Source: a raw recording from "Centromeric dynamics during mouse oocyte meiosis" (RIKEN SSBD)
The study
The collection holds confocal time-lapses of mouse oocytes in meiosis, on SUMO, PIAS ligases, Sgo2 and PP2A at centromeres and on centromeric cohesion.

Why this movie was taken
It is one of several recordings of oocytes expressing mEGFP-Rec8f-mCherry-CENP-C, filed beside a non-cleavable version, Rec8f(nc). By its name, the fusion places a cleavable Rec8 fragment between mEGFP and mCherry-CENP-C, at kinetochores; the design suggests that cutting would separate mEGFP from the kinetochore-bound mCherry. Left: fluorescence, maximum projection of 5 planes 3.9 µm apart; green is mEGFP and magenta mCherry (probable, as the archive's colour key seems copied from another set), so overlap looks white. Right: transmitted light, middle plane only. 165 frames, about 2.03 min apart, 0 to 332.8 min; the stage at time 0 is not recorded. Each panel is 35 µm wide (0.138 µm per pixel). Images are smoothed, gamma 0.8, with fixed contrast per channel; bleaching is uncorrected, a weak channel can show mostly background, and spots outside the planes are missed. Whole-field jumps are probably microscope re-centring. The movie was not selected for its content.

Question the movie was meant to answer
Do the green and magenta signals at kinetochores change relative to each other during the recording, and if so, when and where?

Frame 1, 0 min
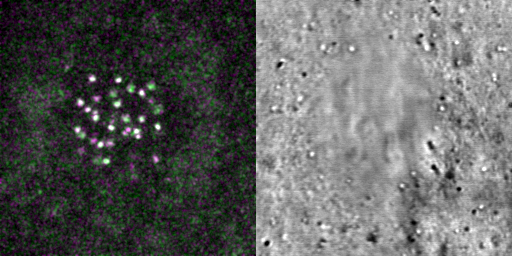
This mouse oocyte is in meiosis, and in meiosis I it carries 20 bivalents, each pairing two homologues held together by Rec8-containing cohesin. From other work, once the spindle checkpoint is satisfied, APC/C destroys securin and cyclin B, freeing separase to cleave Rec8 along chromosome arms so homologues part. Sgo2 with PP2A keeps centromeric Rec8 dephosphorylated and resistant, so sister chromatids stay joined until meiosis II. The sensor puts a Rec8 fragment at kinetochores through CENP-C: cutting should release mEGFP while mCherry stays, so the ratio at each kinetochore would report local separase activity, and perhaps its protection.

The fusion is mostly intact now, since most of the roughly 30 kinetochore foci carry both mEGFP and mCherry. A few look dominated by one fluorophore, but noise, sparse planes or motion between channels could explain that. The kinetochores are spread over a region about 12 µm across with no evident plate or two separated sets, suggesting meiosis I before anaphase, probably prometaphase, although a plate seen end-on could look similar. The surrounding cytoplasm's granules are excluded from a smooth zone around the chromosomes, with no clear nuclear envelope or nucleolus, which fits a spindle region forming after nuclear envelope breakdown.

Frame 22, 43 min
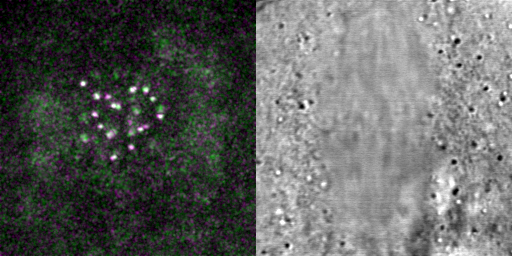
The sensor is still intact and the oocyte is building its spindle, so separase is probably still held inactive by securin and Cdk1–cyclin B1. Most detected kinetochores at 43 min carry both mEGFP and mCherry, and none of the occasional mismatches becomes a lasting loss of mEGFP across the set. About twenty foci are visible now, but the number rose and fell in between, which fits kinetochores slipping between the sparse planes rather than losing the fusion.

The smooth zone has become longer and better bounded, with fine striations running lengthwise, as expected of microtubules in a spindle that is probably now bipolar. The kinetochores keep moving, but still spread about 10 µm along its long axis, with no tight plate or two departing sets, so prometaphase I remains likely. The spindle seen side-on makes the end-on plate I allowed for earlier less likely. What may be the oocyte's edge enters one corner, perhaps through spindle migration, though re-centring or drift could explain it.

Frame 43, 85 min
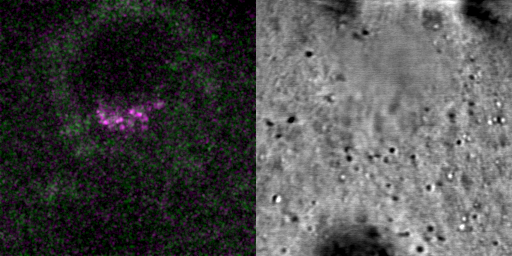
The oocyte has entered anaphase I, and separase has probably become active, cutting the sensor as it cuts arm cohesin. mEGFP and mCherry stayed equal at kinetochores through 65 min. By 67 min the kinetochore cloud is stretching along the spindle and mEGFP has just begun to fall; by 69 min two sets are about 13–15 µm apart, and by 71 min about 18 µm, one near the cortex and one deeper. mEGFP falls in both sets together, to about half of mCherry by 69–71 min, and keeps falling until about 80 min, leaving only a faint remnant at most kinetochores by 85 min. Sensor loss therefore starts with separation and takes roughly ten minutes. Bleaching is unlikely to explain it, since mCherry is held over the same minutes and the cytoplasmic mEGFP haze remains; released mEGFP would simply be diluted there. The loss does not show that endogenous centromeric Rec8 was cleaved, since Sgo2–PP2A may not protect this fragment.

By 85 min the deeper set has compacted into a band, and the cortex pinches above the spindle, probably for polar body extrusion; the outer set is no longer visible. Homologous kinetochores stretched apart on metaphase I bivalents could look as spread as the earlier cloud, so the oocyte may already have been in metaphase I before separation.

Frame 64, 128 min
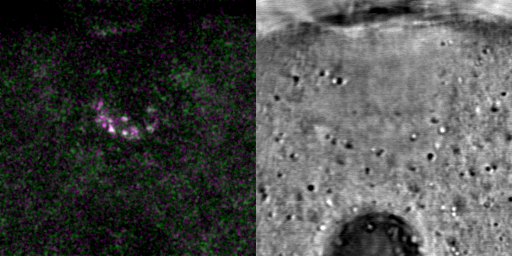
The retained kinetochores are regaining intact sensor, so separase has probably been shut down again as the oocyte moves from anaphase I toward meiosis II. mEGFP is lowest from about 80 to 95 min, begins to rise by about 99 min, and is present at most kinetochores by 112–128 min. Per kinetochore it roughly doubles between 85 and 128 min, while mCherry peaks near 100 min and then returns to about its 85 min level, so the recovery is a real gain of mEGFP rather than loss of mCherry. mEGFP still falls somewhat short of mCherry at 128 min. Loss took about ten minutes while recovery takes tens of minutes, as expected if cutting is enzymatic but recovery needs new or uncut fusion to load. Rebuilt securin and cyclin B1 could be what restrains separase. This recovery does not mean that endogenous Rec8 cohesin is restored.

The kinetochores stay in one crescent, curving toward the cortex around the smooth zone, with no meiosis II plate yet. A faint arc near the cortex at 128 min may be the outer set or haze from an emerging polar body. The cortex is a smooth dome, and no polar body is clear in this plane; one could lie above or below it.

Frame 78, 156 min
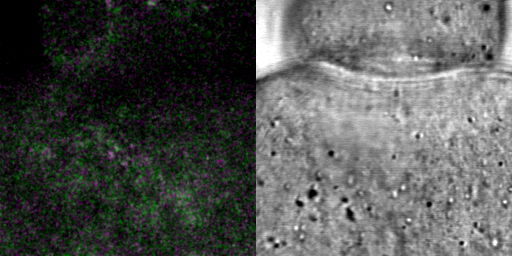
The oocyte has completed its first asymmetric division and is probably assembling the meiosis II spindle with separase still restrained. The rounded lower border of a polar body presses into the oocyte's surface from about 140 min, and by 156 min a polar body about 30 µm across abuts the cortex behind a clear boundary, with a few weak foci that may be its own chromosomes. Its full profile appears as the field jumps between 154 and 156 min, so it was probably made earlier and lay largely outside the field and plane.

The retained kinetochores carry both mEGFP and mCherry through 146 min, and largely still at 152, so the regained sensor is not being cut again. Their crescent straightens by 142 min, then becomes irregular with some foci off the band, perhaps as new microtubule attachments pull on chromosomes, although rotation could look similar. At 156 min only a few dim foci remain, in both channels; a shift out of the sampled planes explains this better than cleavage, which should spare mCherry.

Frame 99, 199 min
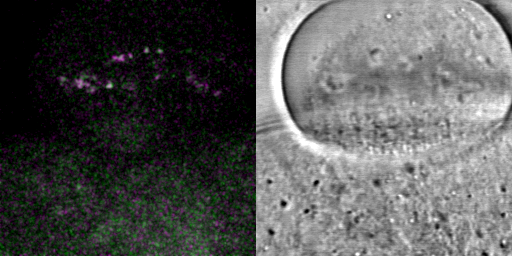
The chromosomes discarded into the polar body have also regained intact sensor, so separase is probably restrained there too. From 160 min about twenty kinetochore foci lie inside the polar body, confirming that the weak ones at 156 min were probably its own; their sudden appearance fits a shift in sampling. The outer set was losing mEGFP at 69–73 min, yet most of these foci now carry mEGFP nearly equal to mCherry. Fresh fusion has therefore probably loaded after division, from an inherited pool or local translation, although the polar body's cytoplasmic haze is weak.

These kinetochores spread apart inside the polar body, from a group about 13 µm wide at 160 min to a broad arc about 22 µm wide by 185–199 min, and keep changing their arrangement, so no compact meiosis II plate forms. Some clusters lean toward mCherry at 199 min, but others retain mEGFP, so this is no synchronous cleavage like anaphase I.

The oocyte's own chromosomes are glimpsed between these views. A few dim foci appear at 162–168 min, and at 193 min a ragged group of roughly ten faint foci lies beside a smooth zone about 12 µm across beneath the cortex, probably the meiosis II spindle region. They include both fluorophores but are too faint to exclude partial cleavage, and they are lost again by 195 min as focus changes.

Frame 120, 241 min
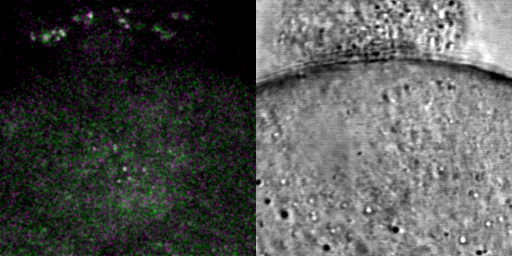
The polar body has probably ruptured. Through 207 min it is a taut, refractile cell that bulges into the oocyte, with thin mEGFP haze filling its cytoplasm. By 209 min its bright edge is gone, the mEGFP haze around its chromosomes has dropped about tenfold to background, its contents are a coarse granular mass with a fine contour standing off one flank, and the oocyte's surface beneath it has sprung from indented to convex. Loss of refractility, soluble protein and pressure within one frame fits breakage of its membrane. A focus shift alone would not remove the haze while the kinetochores stay bright, and neither haze nor rim returns by 241 min. Why it broke is unknown; degeneration or light damage are possible.

The kinetochores keep both fluorophores, as anchored protein would. Their arc, still about 20 µm wide, stops rearranging from 209 min and moves only with the field. Brief leans toward mCherry at 211 min and toward mEGFP at 241 min are reversible. From here this set says little about separase, because the cell that would regulate it has probably died.

The oocyte looks intact. A granule-poor zone about 10 µm across lies beneath its cortex at 221 min and most clearly at 235 min, with up to ten small, separated kinetochore foci partly over and beside it. Some lean toward mCherry, but mEGFP is present in many, so separase is probably still restrained. The zone probably marks the meiosis II spindle, though no plate is evident.

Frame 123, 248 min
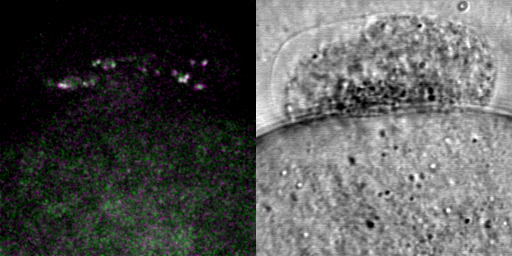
The polar body's remains still hold chromosomes with both fluorophores, but they no longer report a living cell's separase control. Their kinetochores swing from leaning toward mEGFP at 241 min to slightly more mCherry at 244 min, then most carry both by 246–248 min. Cleavage should not reverse within minutes, so this is flicker. The foci keep the same broken arc, about 20 µm wide and unchanged in arrangement, as expected of chromosomes stuck in collapsed cytoplasm rather than pulled by a spindle.

The whole profile shows a granular mass nearly 30 µm wide, with dark granules crowded against the oocyte. A fine contour stands off one side across a clear gap. It lies about where the taut cell's edge stood before 207 min, so it is probably the old polar body surface left around shrunken contents, though the inner face of the zona could look similar.

The oocyte's own foci and granule-poor zone fade by 246 min. With a field shift and changing granules, the meiosis II spindle has probably left the sampled planes rather than disassembled, so its separase state is again unreadable.

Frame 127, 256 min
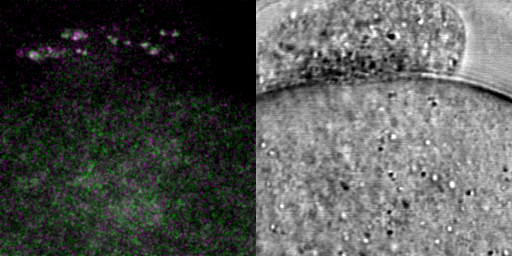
The polar body's chromosomes are not moving relative to one another, as expected if the cell ruptured earlier. The kinetochore clusters keep the same order and spacing along a broken arc about 21 µm wide and move together with the cell boundary, so the arc is shifting with the field rather than contracting or pulling apart. Individual clusters lean briefly toward mEGFP or mCherry, but most carry both at 256 min; the fusion is simply staying on the chromosomes. With no detectable mEGFP haze around them, a working spindle or regulated separase there is unlikely, and granular debris probably holds the arc in place.

In the oocyte, a granule-poor patch roughly 10 µm across lies beneath the cortex again, clearest at 252 min. It may be the edge of the meiosis II spindle returning to the transmitted-light plane, which would support the view that the spindle had slipped out of view rather than disassembled. No convincing kinetochore set accompanies it, so neither its identity nor the oocyte's separase state can be confirmed.

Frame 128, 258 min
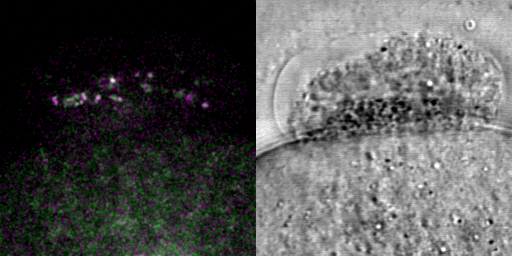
The polar body's chromosomes show no meaningful change over these two minutes. Several kinetochores lean more toward mCherry at 258 min, but others keep mEGFP and the lean is no larger than earlier flicker. Their arc is still about 21 µm wide and has moved with the whole field, so the chromosomes have not travelled within the cell. They lie along the outer border of the dark granules, which fill the space between them and the oocyte; in a probably dead cell this packed debris would hold the arc in place.

The fine contour now curves down to meet the oocyte's surface beside the polar body. The zona's inner face should instead continue around the oocyte, so this favours the polar body's own membrane, left standing where the taut cell's edge used to be while the contents shrank away. The gap contains almost no mEGFP haze, unlike the filled cytoplasm before 207 min.

The oocyte shows no convincing kinetochores or granule-poor patch, so its separase state stays unreadable.

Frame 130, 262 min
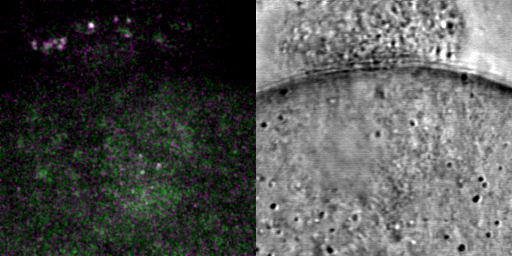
The oocyte probably still has its meiosis II spindle, and the few kinetochores now visible give no hint of renewed separase cleavage. By 262 min a granule-poor zone roughly 9 µm wide and 14 µm long extends inward from the cortex beneath the polar body. Two or three foci carrying both mEGFP and mCherry lie about 13 µm deep, beside the zone's inner end. Granule contrast changes throughout both cells, so a shift in focal plane probably brought them into view; this supports sampling loss over spindle disassembly at 246 min. So few foci, off to one side, cannot show alignment or the state of the other kinetochores.

The polar body's chromosomes stay fixed in their arc about 20 µm wide, with both fluorophores in most clusters and only the small leans seen before. At 260 min the fine contour follows both flanks of the granular mass, which fits a collapsed cell whose old membrane still surrounds its shrunken contents.

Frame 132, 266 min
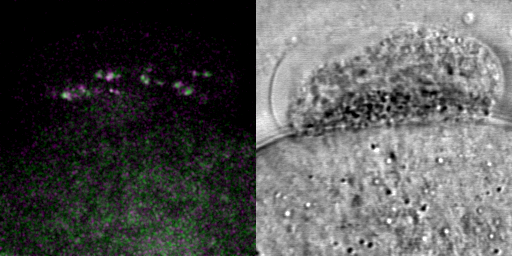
The polar body's chromosomes remain in place with both fluorophores, but in a cell that has probably ruptured this says nothing firm about separase. Their kinetochore clusters keep their order along an arc about 20 µm wide; one end cluster leans toward mCherry at 264 min but carries strong mEGFP at 266 min, a reversal that cleavage would not produce. The arc moves with the whole field, so the chromosomes have not travelled within the cell.

The polar body's outline is now almost complete, about 32 µm across, close to its width when it was taut. It hugs the granules on one flank and stands off them on the other. This fits the old membrane persisting as a shell while the granular contents have settled against the oocyte.

The oocyte's granule-poor zone and few foci are gone by 264 min as granule contrast changes, so the probable meiosis II spindle has likely left the sampled planes. Those brief foci are weak evidence for kinetochores, and the oocyte's separase state is unreadable again.

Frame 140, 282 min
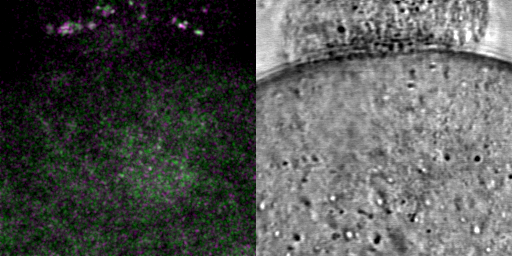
The polar body's chromosomes still hold the fusion, fixed in the remains of a probably dead cell. Most kinetochores carry both fluorophores at 282 min; individual clusters lean toward mCherry at 268 and 280 min, but mEGFP is strong again at 276 and 282 min, so this is flicker rather than progressive cutting. Their arc stays about 21 µm wide and moves with the whole field, now partly beyond its edge, so the chromosomes are not being pulled apart or gathered into a plate. The old membrane still stands off the granules through 280 min, fading only when focus changes.

In the oocyte, a granule-poor patch roughly 10 µm across reappears beneath the cortex at 282 min, with a few very faint foci deeper and to one side, about 13 µm down. This resembles 262 min and may be the meiosis II spindle region coming back into view, but the foci barely exceed the cytoplasmic haze, so they cannot report separase activity or chromosome alignment.

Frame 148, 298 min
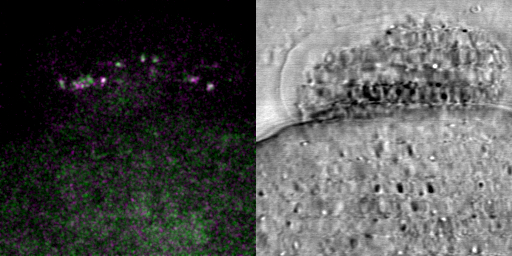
The oocyte still has a substantial set of meiosis II chromosomes, and their sensor looks largely intact, so separase is probably still restrained. At 286 and 288 min a dozen or more small foci lie in a patch about 8 µm across, some 15 µm below the cortex. mEGFP and mCherry are about equal across the set, unlike anaphase I, when mEGFP fell to less than half of mCherry; slight cleavage at single foci cannot be excluded. They overlap the inner part of a granule-poor zone about 12 µm wide, probably the spindle region. Their even spread could be a metaphase II plate seen end-on or unaligned prometaphase chromosomes.

Foci and zone vanish at 290 min, return at 292–294 min and are gone again by 296–298 min. Such switching, as the polar body's signals change inversely, indicates changing focus. That the set returns in one place makes the sparse deep foci at 262 and 282 min probably kinetochores too.

The polar body's kinetochores keep both fluorophores and their fixed arc of about 21 µm, as debris-bound chromosomes would. The oocyte's set shows no anaphase-like separation.

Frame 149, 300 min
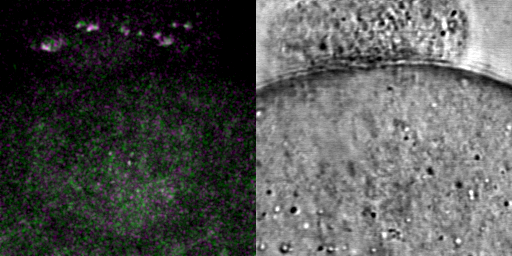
The oocyte shows no new separase activity over these two minutes, and its meiosis II spindle is probably partly back in view. A granule-poor zone extends inward from the cortex again. A few dim foci lie about 12 µm deep, near its inner part, as at 262 min. At least one seems to carry both mEGFP and mCherry, but so few cannot show the oocyte's separase state or chromosome alignment.

The ruptured polar body's kinetochores lean slightly toward mCherry at 300 min, but mEGFP persists in every main cluster and the lean is within earlier flicker. Their arc is still about 20 µm wide and has moved with the oocyte's cortex. The grouping of foci within it differs, probably because the planes now cut the polar body at another level; granule contrast also changes, and the old membrane standing off one flank is no longer clear.

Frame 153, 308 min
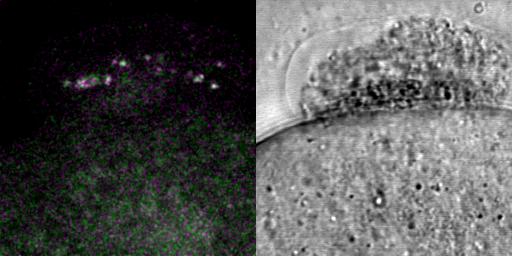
The oocyte's meiosis II chromosomes show no anaphase-like change, so separase is probably still restrained. Two or three deep foci at 304 min become about six by 306 min, in a patch roughly 5 µm across, 12–17 µm below the cortex. The brightest carry both mEGFP and mCherry, while others lean either way within the noise. They lie where the set seen at 288 min lay, so the chromosomes have probably stayed in place; too few are visible to judge alignment. They vanish at 302 and 308 min, exactly when the polar body's standing-off membrane and dark granules sharpen, so focus is alternating between two levels.

The polar body's kinetochore grouping switches the same way, so it reflects focus rather than regrouping. Its arc remains about 20 µm wide, with both fluorophores in the main clusters, still fixed in the remains of the ruptured cell.

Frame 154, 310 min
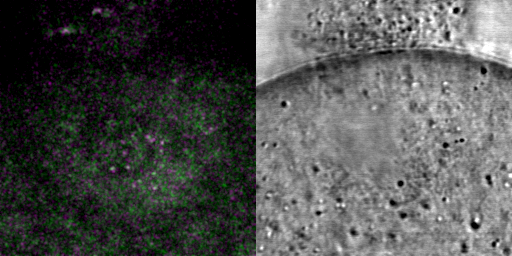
The oocyte's meiosis II chromosomes are back in view in about the same place, still without an anaphase-like separation. Roughly eight to ten dim foci lie in a patch about 7 µm across, 11–18 µm below the cortex, as at 288 and 306 min. They overlap the inner side of a granule-poor zone about 11 µm wide, probably the spindle region from which organelles are excluded. Several foci lean toward mCherry, but averaged over the set the two fluorophores remain close to equal, far from the loss seen in anaphase I; at this brightness, one frame cannot settle single foci. The foci form no clear plate.

The two clusters still visible in the polar body's remains keep their spacing and both fluorophores, moving with the oocyte's cortex as the field shifts by about 8 µm. The clusters at the other end should still lie in the field but are missing in both channels, which favours lost sampling over cleavage. The old membrane fades too, so focus has probably switched again.

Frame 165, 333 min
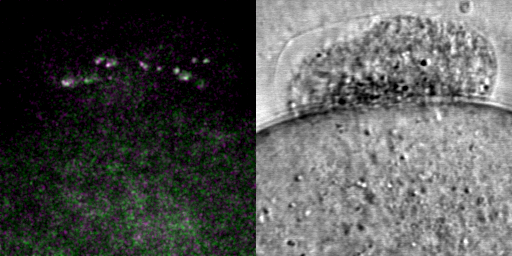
The recording ends with separase probably still restrained in the oocyte. Several dim kinetochores reappear at 317, 321, 329 and 331 min, again about 12–17 µm below the cortex near a granule-poor zone. The set leans toward mCherry at 321 and 329 min but is balanced at 317 and 331 min, so neither these leans nor the mCherry-leaning foci at 310 min became a lasting loss. They vanish whenever the polar body's membrane and dark granules sharpen, as at 325 and 333 min, which again indicates alternating focus. Chromosomes holding this place without separating fit the metaphase II arrest that Emi2 maintains in other work by inhibiting APC/C (PMC11811201), but no plate is clear.

In the ruptured polar body, most kinetochore clusters carry both fluorophores at 333 min in an arc still about 20 µm wide and little changed since 209 min; they report protein left on chromosomes, not separase control.

Across the movie, the only synchronous mEGFP loss came at anaphase I, from 67 to about 80 min. mEGFP had largely returned at the oocyte's kinetochores by 128 min, and was present in the polar body once its chromosomes were clearly sampled at 160 min.

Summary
In oocyte meiosis, securin and Cdk1–cyclin B restrain separase until APC/C destroys them; separase then cuts Rec8 along chromosome arms, while Sgo2–PP2A protects centromeric Rec8 (known from other work). The sensor places a Rec8 fragment at kinetochores, where cutting should release mEGFP and leave mCherry–CENP-C.

From 0 to about 65 min, visible kinetochores carried both fluorophores equally as a spindle region became defined, consistent with prometaphase to metaphase I. At 67–69 min they split into two sets, about 18 µm apart by 71 min, and mEGFP fell in both: anaphase I had begun and separase was probably active. mEGFP returned to the oocyte's kinetochores between about 99 and 128 min, so separase was probably restrained again. A polar body was partly visible from 140 min, and its kinetochores carried both fluorophores from 160 min, spreading into an arc about 20 µm wide. Between 207 and 209 min the polar body probably ruptured, and its chromosomes stopped moving relative to one another. The oocyte's own set was seen intermittently, most fully at 286–294 min, without a second anaphase or a clear meiosis II plate.

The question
Yes, clearly for anaphase I. mEGFP began to fall relative to mCherry at 67 min, reached about half by 69–71 min in both separating sets, and was lowest, at under half its starting ratio, from about 80 to 95 min. It was rising by 99 min and present at most retained kinetochores by 112–128 min; per kinetochore it roughly doubled while mCherry ended near its 85 min level, so the gain is real. Polar body kinetochores had mEGFP from 160 min, but their recovery was not followed, and after 209 min they no longer report a living cell. Later leans were reversible flicker. Where the oocyte's meiosis II kinetochores could be seen, the two fluorophores were about equal overall, so a loss like that of anaphase I is unlikely, though slight cleavage cannot be excluded. In a companion oocyte with the non-cleavable Rec8f(nc), both fluorophores stayed equal through anaphase I and afterwards; a second cleavable oocyte lost and regained mEGFP as here. This makes cleavage at the Rec8 fragment the likely cause. Separase itself was not tested.

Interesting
1. The sensor was cut at nearly all visible kinetochores in anaphase I, when centromeric Rec8 should be protected. Separase may reach kinetochores, with protection acting on Rec8 itself or only at Sgo2–PP2A sites nearby. The cleavage is fairly certain, this interpretation moderately so. Test: tether PP2A beside the sensor, and use separase-null oocytes.

2. mEGFP returned within tens of minutes, suggesting that new or uncut CENP-C fusion loads onto meiotic kinetochores after anaphase I. I am fairly sure of the gain, less so of its source. Test: photobleach or photoconvert the non-cleavable fusion, with and without blocking translation.

3. The polar body probably ruptured within one frame: it lost its refractile edge, its mEGFP haze and its push against the oocyte, while its kinetochores kept the sensor for two more hours. The sudden change is clear, rupture the likeliest reading, its cause a guess. Persisting sensor in a dead cell is not evidence of restrained separase. Test: a viability dye with dense z-sampling, and unimaged oocytes to check for light damage.

